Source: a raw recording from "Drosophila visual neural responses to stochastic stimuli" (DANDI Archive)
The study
The authors altered ion channel expression in single cell types of the fly motion-detection circuit and imaged neurons by two-photon microscopy while living flies viewed visual stimuli, to ask how input timing sets the speed tuning of direction-selective T4 (light edges) and T5 (dark edges) cells.

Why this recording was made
It is one of many, and was not chosen for what it shows. This female Drosophila overexpresses the potassium channel slowpoke in Mi1, an excitatory input to T4. T4 and T5 in the optic lobe carry GCaMP6f, brighter when calcium rises. Left: fluorescence, fixed contrast. Right: dF/F against each pixel's 25th percentile in the clip, from -60.2% (black) to +770.8% (white), so no change is nearly black. The clip covers 0 to 59.69 s (raw frames 1-780 of 12762), four averaged per frame, about 0.31 s apart, taking 13 Hz as the rate (the series header says 3 Hz). Stimuli included isolated bars, but what was shown when is not stored. Stripes or uniform flicker are probably stray stimulus light. Motion correction may leave jumps and black margins; 15 raw frames were moved back. Scale is not recorded; orientation may be rotated or mirrored.

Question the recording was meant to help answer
How do T4 and T5 cells respond to visual stimuli when Mi1 is altered?

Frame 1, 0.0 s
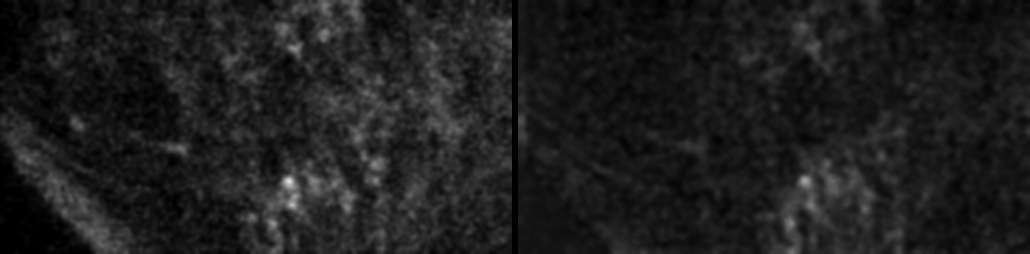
T4 and T5 are the first strongly direction-selective neurons in the fly's motion pathway. From other work, T4 dendrites in medulla layer 10 combine fast excitation from Mi1 and Tm3 with spatially offset inhibition, including Mi9 and the slower Mi4, so that excitation arrives at the right time for one direction of a moving light edge. T5 does the equivalent for dark edges in the lobula, using Tm inputs rather than Mi1. Both send axons to four lobula plate layers, each preferring one cardinal direction. Slowpoke is a calcium-activated potassium channel, so extra copies in Mi1 probably repolarize it sooner and shorten its drive to T4. The experiment asks whether that changes T4's timing, with T5 as a largely separate comparison.

At this moment most of the T4/T5 population is near baseline calcium, since dF/F is almost uniformly dark, including in the close-up. One cluster of small, bead-like neurites or terminals already has moderately raised calcium, and a second patch across the neuropil is fainter. Such local activity suits retinotopic columns answering a stimulus in part of the visual field, but spontaneous activity is possible. The broad band along the tissue edge is fluorescent yet hardly raised in dF/F, so its brightness does not indicate activity. Which neuropil or layer each cluster occupies cannot be told from this frame.

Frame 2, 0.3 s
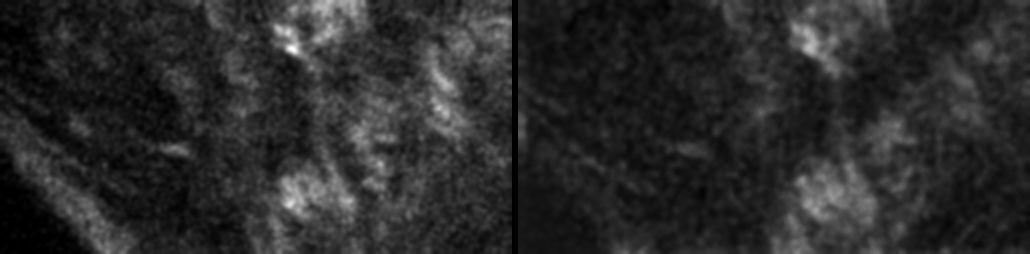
Calcium rises together in several separate groups of T4/T5 processes within about 0.3 s. The cluster that was faint at the start now has the strongest rise, several-fold above its baseline. The cluster already active has filled out from a few bright beads into a broader patch, and weaker patches have appeared beside it and farther across the neuropil. The edge band and the neuropil next to it stay low, and landmarks there hold their position, so tissue movement is an unlikely cause.

Near-simultaneous onset in separate patches points to shared visual drive more than to independent spontaneous activity, though without stimulus timing this is an inference. The patches could be different columns, or dendrites and axon terminals of the same cells. The neurons were probably depolarized enough to open voltage-gated calcium channels, with GCaMP6f smoothing the faster voltage change. T4 and T5 cannot be separated here, so no effect of slowpoke in Mi1 can be read from this rise.

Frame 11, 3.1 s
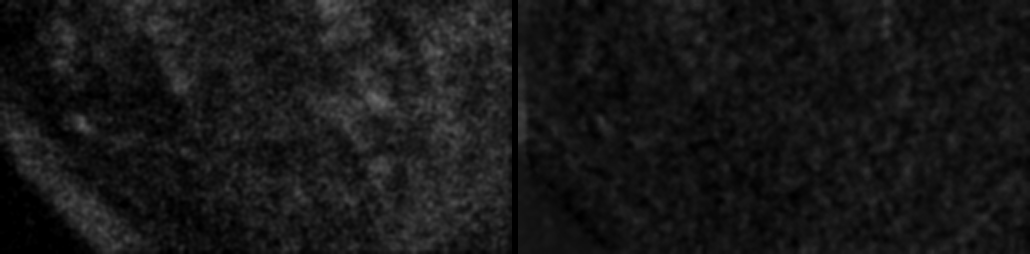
The T4/T5 processes return to resting calcium within about 2 s, so this was a brief, self-limited response. The decline is staggered. By 0.6 s the cluster that was active first has shrunk most, to a small core. The strongest cluster has lost about a third of its rise but stays broad and keeps its outline, and faint beads have newly risen on the edge-band side of the neuropil. Excitation may have reached different columns or subtypes slightly apart in time, as a moving or changing stimulus would produce. Most of the remaining signal is lost between 0.6 and 1.2 s. At 1.5 s one small strand beside the strongest cluster briefly lights up again to nearly fourfold its baseline, with a faint curved fibre across the neuropil, so a few neurons received late drive. That too is fading by 1.8 s, and the neurites are quiet by 3.1 s.

Synaptic drive probably ended, voltage-gated calcium channels closed, and pumps and exchangers cleared the calcium. GCaMP6f itself takes a few hundred milliseconds to dim, so this decay cannot measure how quickly slowpoke repolarizes Mi1. Beads that remain visible in the fluorescence are barely raised in dF/F, and reflect resting indicator signal rather than continuing activity.

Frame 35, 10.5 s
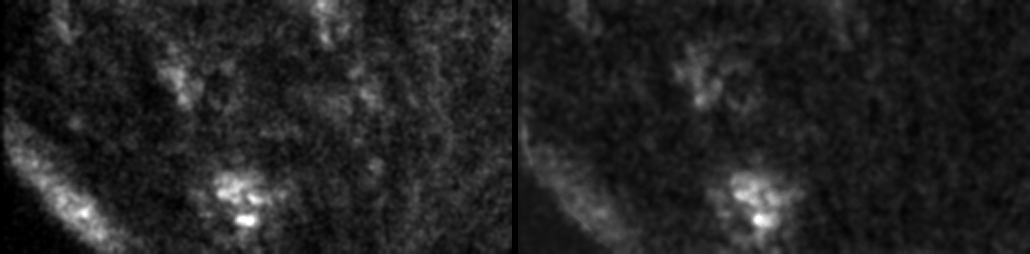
The T4/T5 population stays close to resting calcium until 9.2 s, then several groups respond together from 9.5–9.8 s. Two clusters lead: a compact one of bead-like processes, barely visible at rest, and one deeper in the neuropil, each raised almost threefold above baseline at 9.8 s. They then part. By 10.5 s the compact cluster has climbed to about fivefold while the deeper one has already begun to fall. Smaller patches are faintly active, and much of the remaining neuropil stays quiet. The long silence followed by a joint onset suits a stimulus driving the columns that view it, though the stimulus was not recorded.

The edge band now brightens and rises in dF/F, so it contains responsive processes, although its resting brightness is not activity. Its calcium rises first at one end, at 9.8 s, and the peak has moved toward the middle and other end by 10.5 s, as if excitation were crossing neighbouring columns. Because its baseline is higher, the same added fluorescence gives a smaller dF/F. Band and clusters could be different compartments of the same neurons, such as dendrites and terminals, but this is a guess. The tissue holds its position, and a slight focus shift is unlikely to explain such a large, patchy rise.

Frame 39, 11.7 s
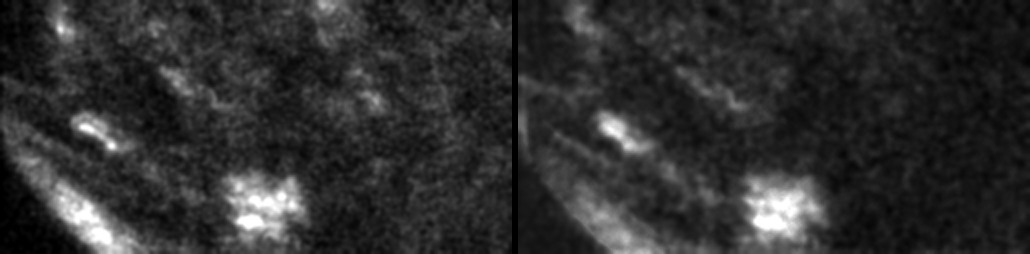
The T4/T5 response keeps building for at least 1.2 s and recruits new processes, so it already outlasts most of the first, brief episode. In the strongest cluster, the bright bead stays in place while calcium spreads through the processes beside it, mainly on the side away from the edge band, and the opposite flank weakens. This directional recruitment suits excitation passing to neighbouring columns as a stimulus moves or a second one appears, though GCaMP6f accumulation during sustained drive would also make the core brighter.

The deeper cluster follows another course, fading to a thin strand as the edge band strengthens. Then, between 11.4 and 11.7 s, a short, elongated group of processes near the band switches on abruptly, with faint thin neurites alongside. Its late onset suggests a different column or direction-selective subtype reaching threshold, although a small focus shift could contribute. Without stimulus timing, the long response cannot be attributed to slowpoke in Mi1.

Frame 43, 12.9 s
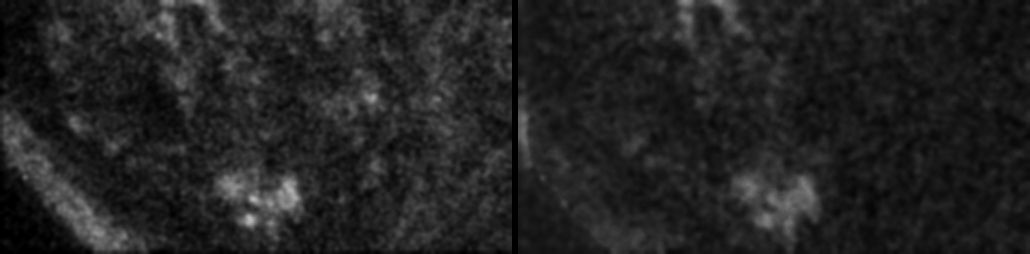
Calcium activity now passes from one group of T4/T5 processes to the next, and then most of the population relaxes together. The group near the edge band that switched on last is already fading at 12.0 s, just as its neighbour on the side toward the strongest cluster lights up. That neighbour dims by 12.3 s, while the cluster's near flank stays active. Processes across the neuropil also take turns, with activity shifting in roughly the same direction from 11.7 to 12.6 s. This succession suits a stimulus edge or bar crossing neighbouring retinotopic columns, and makes a moving stimulus a better explanation for the late onset than slow approach to threshold. Population activity in five other flies filmed from the same starting point, one of them a genetic control, also peaks at 11.7–12.3 s, as here, so a shared visual stimulus is far more likely than spontaneous activity.

The edge band does not relax as one. Most of its length is losing calcium by 12.0 s, while the end that had responded first rises again and peaks at 12.3 s, probably from a second pass of excitation. The strongest cluster declines quickly from 12.3 s. It and the distant processes remain modestly raised at 12.9 s. Slowpoke's effect cannot be isolated.

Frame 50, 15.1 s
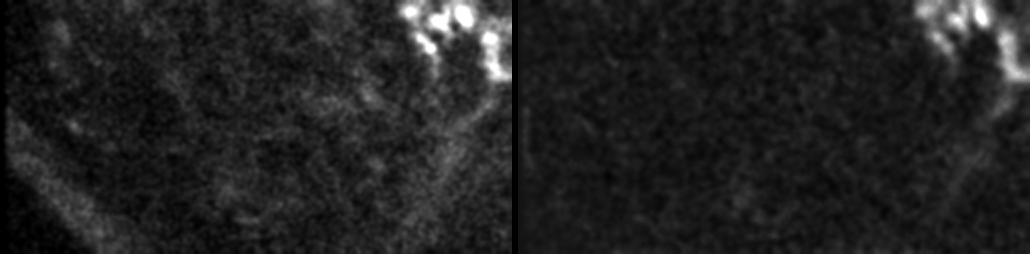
The T4/T5 processes active in the last response return to rest, and a different group then responds strongly. The earlier cluster loses most of its calcium between 12.9 and 13.5 s and is nearly at baseline by 14.2–14.5 s, consistent with calcium clearance and GCaMP6f unbinding after drive ends. At 14.8 s one bead and a thin strand brighten faintly at the far side of the neuropil, away from the edge band. By 15.1 s that strand and neighbouring beads have risen several-fold.

This rapid, confined onset suits a stimulus reaching columns that view another part of the visual field, although spontaneous activity remains possible. The earlier cluster and edge band stay quiet and landmarks hold, so neither global excitation nor tissue movement explains it well. A curved neurite leading away from the active group also gains a little calcium, probably because depolarization reaches its connecting fibre, where calcium entry may be weaker. Whether it is T4 or T5 is unclear, so slowpoke's effect remains unresolved.

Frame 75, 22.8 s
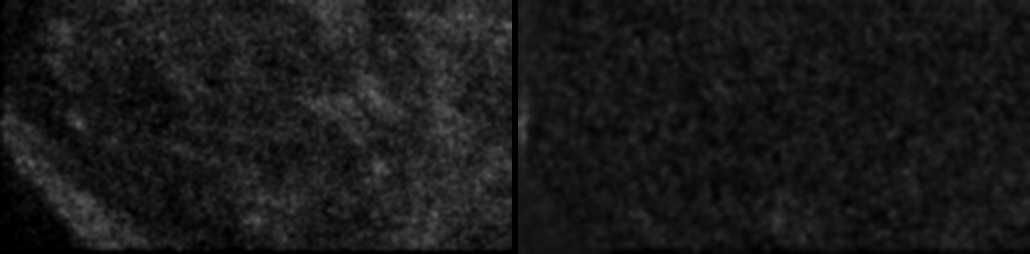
The T4/T5 group at the far side of the neuropil first climbs to one of the strongest responses of the clip so far, then returns to rest, and no new group responds strongly by 22.8 s. At 15.4–15.7 s its beads pass the top of the dF/F range, and the curved connecting fibre fills to nearly threefold its baseline. By 16.3 s the beads are still several-fold above baseline, but the strand beside them and the fibre have weakened. By 17.5 s most of the calcium is gone; one bead keeps a modest rise, which is only a trace at 19.1 s and absent by 20.3 s. A weak rise in the cluster that led the previous response, at 17.8–18.5 s, is close to what a small focus change could produce.

Drive to the group has probably ended, with clearance and GCaMP6f unbinding shaping the fall. The lingering bead may have loaded more calcium, cleared it more slowly or received later input. Small shifts in position or focus may alter some beads and the fibre, but the group is already dim when landmarks match those at 16.3 s, so the loss is real. The quiet afterwards again suits separate stimuli with pauses between them, and offers no measure of slowpoke's effect.

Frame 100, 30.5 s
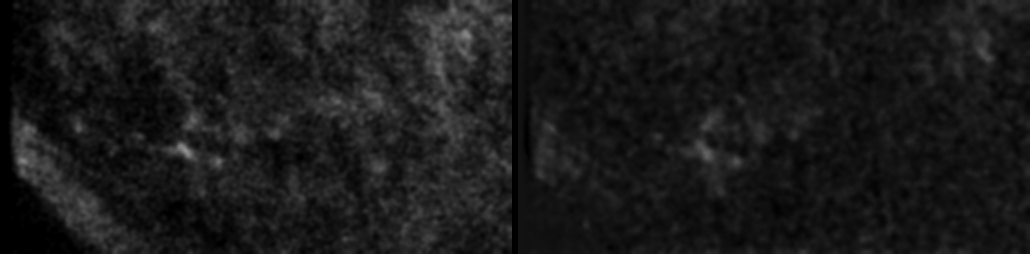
The T4/T5 population leaves rest with a strong response, and activity then moves through several groups for at least 6 s. At 23.4–23.7 s thin fibres and a mid-neuropil group rise first. At 24.0 s a chain of beads beside the edge band rises more than fivefold, with single beads at the top of the dF/F range, and the fibres running from it brighten. By 24.6–24.9 s the chain is dimming while the neighbouring group, farther from the band, takes over, and the fibres have nearly faded by 25.2 s. The fibres probably admit less calcium and, being thin, clear it faster than the beads.

A distant string of beads is active at 25.8–26.5 s amid a weak, diffuse rise, which may be many lightly driven processes or out-of-focus signal. A central cluster then dominates from 26.8–27.1 s, is already declining by 28.0 s and is only a remnant at 30.5 s. The first handovers run away from the band, as a moving stimulus would produce, but the last turns back, so several stimuli or different subtypes are equally plausible. The edge band is silent throughout the strong phase and rises only slightly from 26.8 s, in contrast to its large response at 10–12 s. The band and chain therefore probably prefer different stimuli. Slowpoke's effect remains untestable here.

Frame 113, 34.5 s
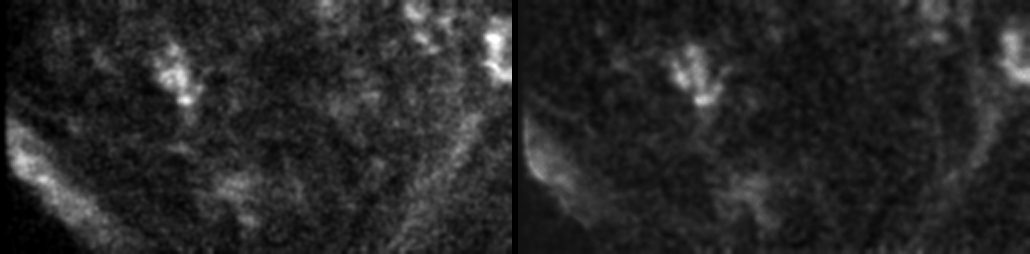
The T4/T5 population first falls almost silent, then answers with a strong response that passes between regions within about a second. The central cluster has declined to a weak remnant by 32.6 s. By 33.2 s the far-side group is rising, and at 33.5 s it exceeds the top of the dF/F range. Overall it is no stronger than at 15.7 s, yet its curved connecting fibre fills more, to about fourfold its baseline at 33.8 s against nearly threefold before. The brightest processes now lie where the fibre meets the group, so a different subset of neurons, with axons in this fibre, is probably driven.

By 34.5 s that group has shrunk to a smaller core and the fibre has dimmed. Meanwhile, activity in the mid-neuropil has extended from the old cluster along a strand to a newly bright cluster, with the edge band and a diffuse patch also raised. The band rises first at the same end as in the response at 9.8 s. It keeps its place, so gross movement is unlikely, though a focus change could contribute. This handover suits a moving stimulus or successive stimuli driving different columns or subtypes. Slowpoke's contribution still cannot be separated.

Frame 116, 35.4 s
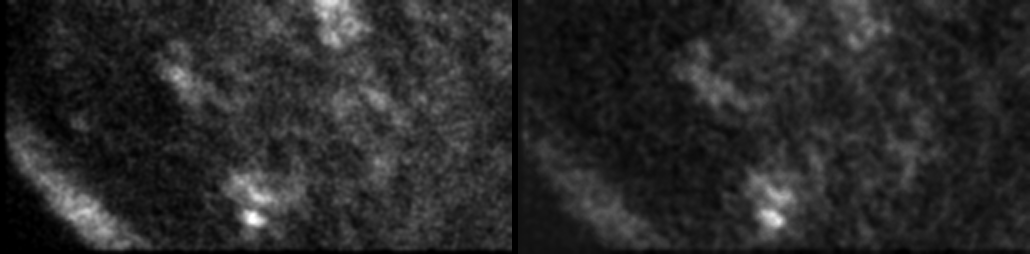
The T4/T5 response continues to pass between groups: drive has probably ended for the far-side group and is now reaching others. The far-side group loses most of its calcium by 34.8 s and is almost at rest by 35.4 s, as its connecting fibre fades. Meanwhile the diffuse patch near the edge band gains a sharp bead at 34.8 s, becoming the strongest active group by 35.1 s. Another cluster, at the far margin of the mid-neuropil, rises from a trace over the same time and is still active at 35.4 s. The bright mid-neuropil cluster holds through 34.8 s, then declines.

Within the edge band, the calcium peak weakens and moves along its length, which suits a stimulus crossing neighbouring retinotopic columns. The two handovers run in different directions, so they may involve separate layers, compartments or stimuli. A small shift or focus change may add to the hazier signal at 35.4 s, but cannot produce opposite changes across the neuropil. Slowpoke's effect remains unresolved.

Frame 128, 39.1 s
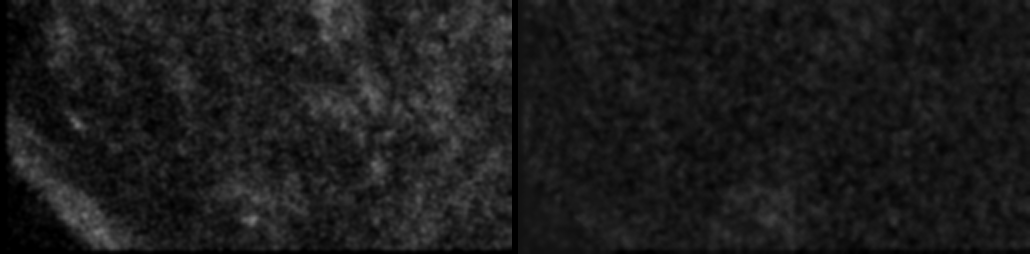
T4/T5 activity recruits more processes, then nearly the whole population returns to rest. The mid-neuropil cluster that had been declining reactivates by 36.0 s, several-fold above baseline, so it probably received renewed drive. By 36.6 s calcium is also raised in a lacework of thin, looping processes between this cluster and the neuropil margin, which includes the small groups beside the edge band that switched on late at 11.7 s. The loops could be arbors around unlabelled tissue or the rims of cell bodies. The tissue shifts slightly here, so a focus change may help reveal them.

The lacework and mid-neuropil cluster have largely faded by 37.2 s and 37.8 s respectively. The group near the band lasts longer: its activity spreads to the flank away from the band by 37.2 s, then falls to a trace at 39.1 s as the band also quiets. The same groups, with the band's peak again moving from the same end to the other and the same late spread across the patch, responded about 24 s earlier. A repeat this close in place and order points to a recurring stimulus crossing the same retinotopic columns, and makes spontaneous activity unlikely. Slowpoke's effect cannot be separated from stimulus timing.

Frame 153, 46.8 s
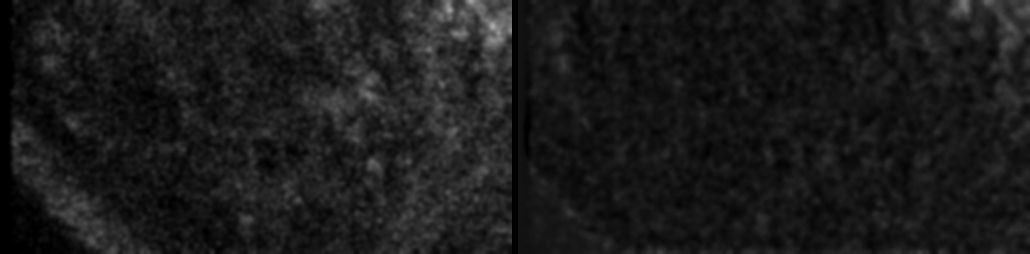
The T4/T5 population stays close to rest for about 5 s, then the far-side group, in the part of the neuropil farthest from the edge band, becomes active for a third time. The trace left near the band is gone by 41.5 s. Its beads and fine strands are faintly raised again at 44.3–45.5 s, roughly doubling at most, which is too weak to separate from a small focus change.

The far-side group is clearly active by 45.5 s, with a moderate rise amid a haze along the neuropil margin. It peaks at about threefold its baseline at 45.8 s, well below its responses at 15.7 and 33.5 s, and the curved fibre barely joins in. By 46.8 s the haze has thinned, leaving distinct beads and a strand, while the edge band stays quiet. A local onset after a long pause again suits a stimulus reaching columns that view another part of the visual field. The haze was probably many weakly driven or out-of-focus processes. The group runs out of the imaged area, so its strongest activity may be unseen, and this modest rise says nothing about slowpoke's effect.

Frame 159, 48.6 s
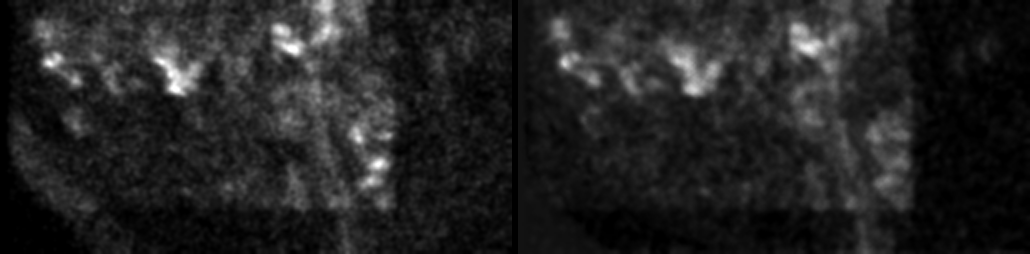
The T4/T5 population rests briefly, then mounts a strong new response that recruits groups one after another within about 0.6 s. The far-side group was already fading at 46.8 s and has nearly returned to baseline by 47.4 s. At 48.0 s a compact cluster elsewhere in the neuropil rises, and by 48.3 s its V-shaped processes are about sevenfold above baseline. A neighbouring group, barely raised at first, is bright by then, and a long, thin fibre near it gains calcium, probably from depolarized neurons it connects. The edge band stays quiet.

At 48.6 s the V-shaped cluster starts to decline as its neighbour strengthens, and beads beside the edge band and at the opposite end of the neuropil switch on. Straight-edged dark margins show that the tissue jumped within this frame, so darkness there is lost image, not silence. Away from the margins the structures stay in place, and the beads beside the band occupy the sites that were active at 24.0 s, so the new groups are real. Onset after a long pause, with the chain beside the band active and the band silent, resembles that earlier response about 24 s before. A recurring stimulus is the likeliest cause. Slowpoke's effect cannot be judged here.

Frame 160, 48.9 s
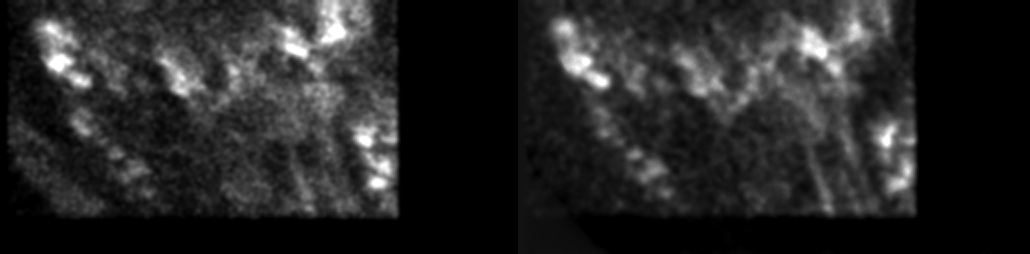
The T4/T5 response is still spreading: the groups at both ends of the imaged neuropil reach their peak while the V-shaped cluster declines on the side that led. The beads beside the edge band climb from about fourfold to sevenfold above baseline, the V's neighbour to almost eightfold, and the beads at the opposite end double their rise. The second arm of the V also gains calcium, so drive is passing along this cluster rather than simply ending. Parallel fibres leading from the active groups stand out as well, probably because they carry the depolarized neurons and take up some calcium.

The tissue has jumped, and wide dark margins mark where nothing was recorded, including the far-side group's position, so its activity is unknown. In the remaining area the structures still match their resting positions closely, so the rises can be compared with baseline. The edge band stays at resting fluorescence where it is visible, which argues against a large change of depth and shows again that the band does not join this kind of response. The jump may reflect a movement of the fly, but no cause is recorded. Slowpoke's effect cannot be read here.

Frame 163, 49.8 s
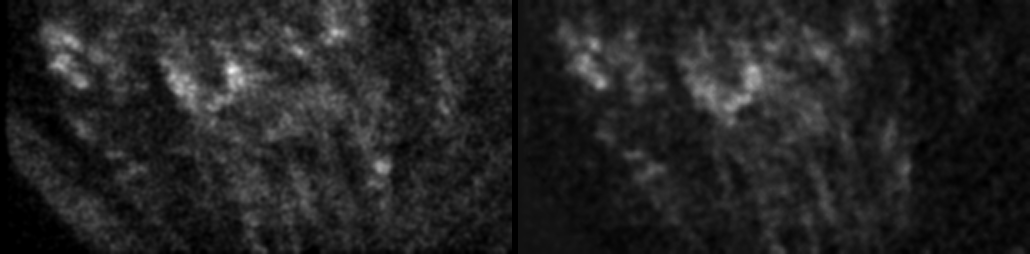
Most T4/T5 groups that were active are now losing calcium, while the V-shaped cluster keeps its rise and becomes the most active. The beads farthest from the edge band fall first and keep only a modest rise at 49.5–49.8 s, although they lie at the edge of the lost image, which exaggerates the drop. The groups on either side of the V fade more gradually and are still two- to fourfold above baseline, and the connecting fibres dim too. One arm of the V strengthens until about 49.5 s, reaching over fivefold, as its neighbours and the V's other arm decline, so it probably received later or longer drive; the rest shows ordinary clearance and GCaMP6f unbinding.

The main groups keep their places as the dark margins disappear, and the edge band stays near resting fluorescence, so the fading is probably real and not a change of depth. The order in which the groups peak, from the V's first arm to the outer groups and then to its second arm, suits a stimulus reaching different columns or subtypes in turn. Slowpoke's effect remains unresolved.

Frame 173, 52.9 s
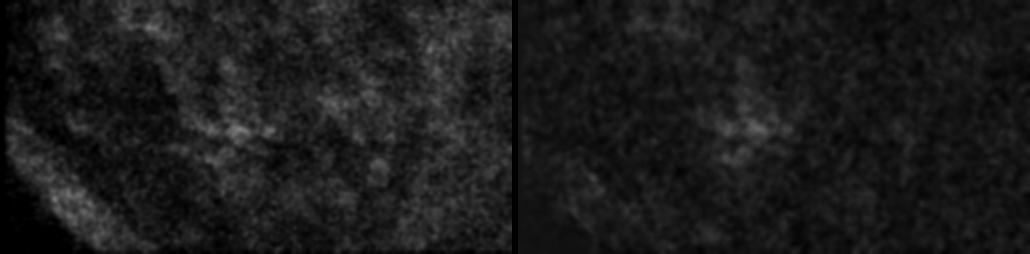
The T4/T5 population is relaxing toward rest, with local activity along the way. The V-shaped cluster loses much of its calcium by 50.5 s and is largely gone by 51.4 s. A compact bead pair beyond it, deeper in the neuropil, stands out from 50.8 s and holds its place through 52.0 s. It then fades, leaving only a weak, branched remnant beside it at 52.9 s. On the far side, a bead and strand are raised at 51.4 s, and a neighbouring strand at 52.0 s, before they too quiet. Fresh drive to other columns probably overlapped with calcium clearance.

The bead pair lies in the central cluster that dominated from about 27 s, and again it becomes active some 2.5–3 s after the response began, though only about half as strongly. The edge band also repeats its earlier behaviour, staying at rest through the strong phase and gaining only 15–40% from 50.8 s. These parallels suggest that a similar stimulus sequence has returned after about 24 s. The band's steady fluorescence until 50.5 s gives no sign of a large depth change, although a small one could alter single beads. Slowpoke's effect remains unresolved.

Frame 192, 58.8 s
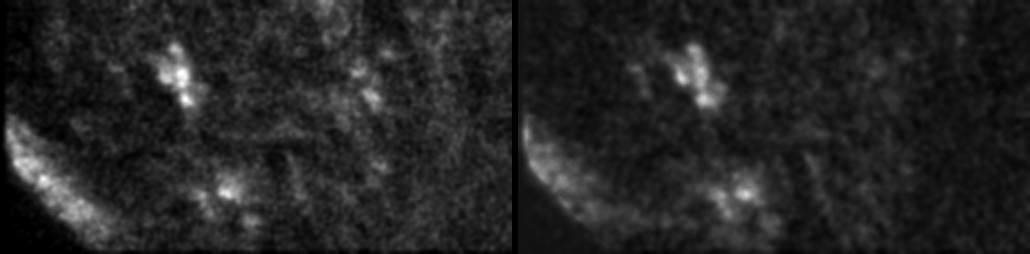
The T4/T5 population settles to rest, then mounts a strong response involving several groups at once. The branched remnant fades by 54.8 s, and only weak local rises occur until 56.9 s. The far-side beads that remain visible in fluorescence are barely raised in dF/F, so they mostly report resting indicator.

At 57.8 s calcium is modestly raised in a thin, beaded arc, in a patch across the quiet gap from it and in fine fibres by the edge band. Within the next second, a compact cluster overlapping the arc and beads in the patch rise several-fold, and the edge band gains calcium, most at the end that also led at 9.8 and 34 s. The same set of cluster, patch and band responded at 10–13 s and 34–38 s. This third joint onset after another interval of about 24 s points to a repeating visual stimulus, perhaps reaching dendrites and terminals of the same neurons, and makes spontaneous activity unlikely. A focus change may have helped reveal the arc and fibres, but is less likely to explain strong rises in separate places. Without knowing the stimulus, slowpoke's effect on T4 remains unresolved.

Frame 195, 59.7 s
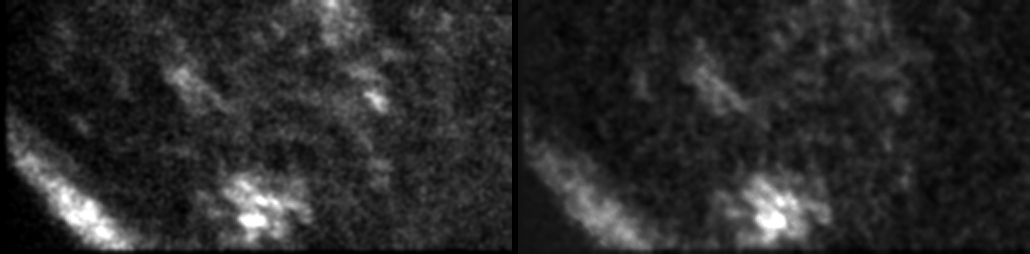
T4/T5 activity moves from one region to another and is still strong as the clip ends. The compact cluster, which led at 58.8 s, loses calcium steadily and is only modestly raised by 59.7 s. Meanwhile the patch across the quiet gap builds: a bead that was faint at 58.8 s reaches the top of the dF/F range by 59.4 s, and neighbours on the flank away from the edge band join it as those nearer the band fade. The peak within the edge band also travels along its length, leaving one end dimmer.

These ordered shifts suit a moving stimulus crossing neighbouring retinotopic columns, with the band and patch perhaps holding different compartments of the same neurons. The band's peak ran in this same direction at 9.8–11.4 s and 34–37 s, and the patch spread to the same flank each time, so the direction is a property of the repeated stimulus and the map, not chance. Parallel streaks in both clusters at 59.7 s suggest tissue motion, so the late widening is less certain; the handover had already begun. Responses clearly persist with slowpoke overexpressed in Mi1, but without the stimulus or T4/T5 identity, this clip cannot show how it alters them.

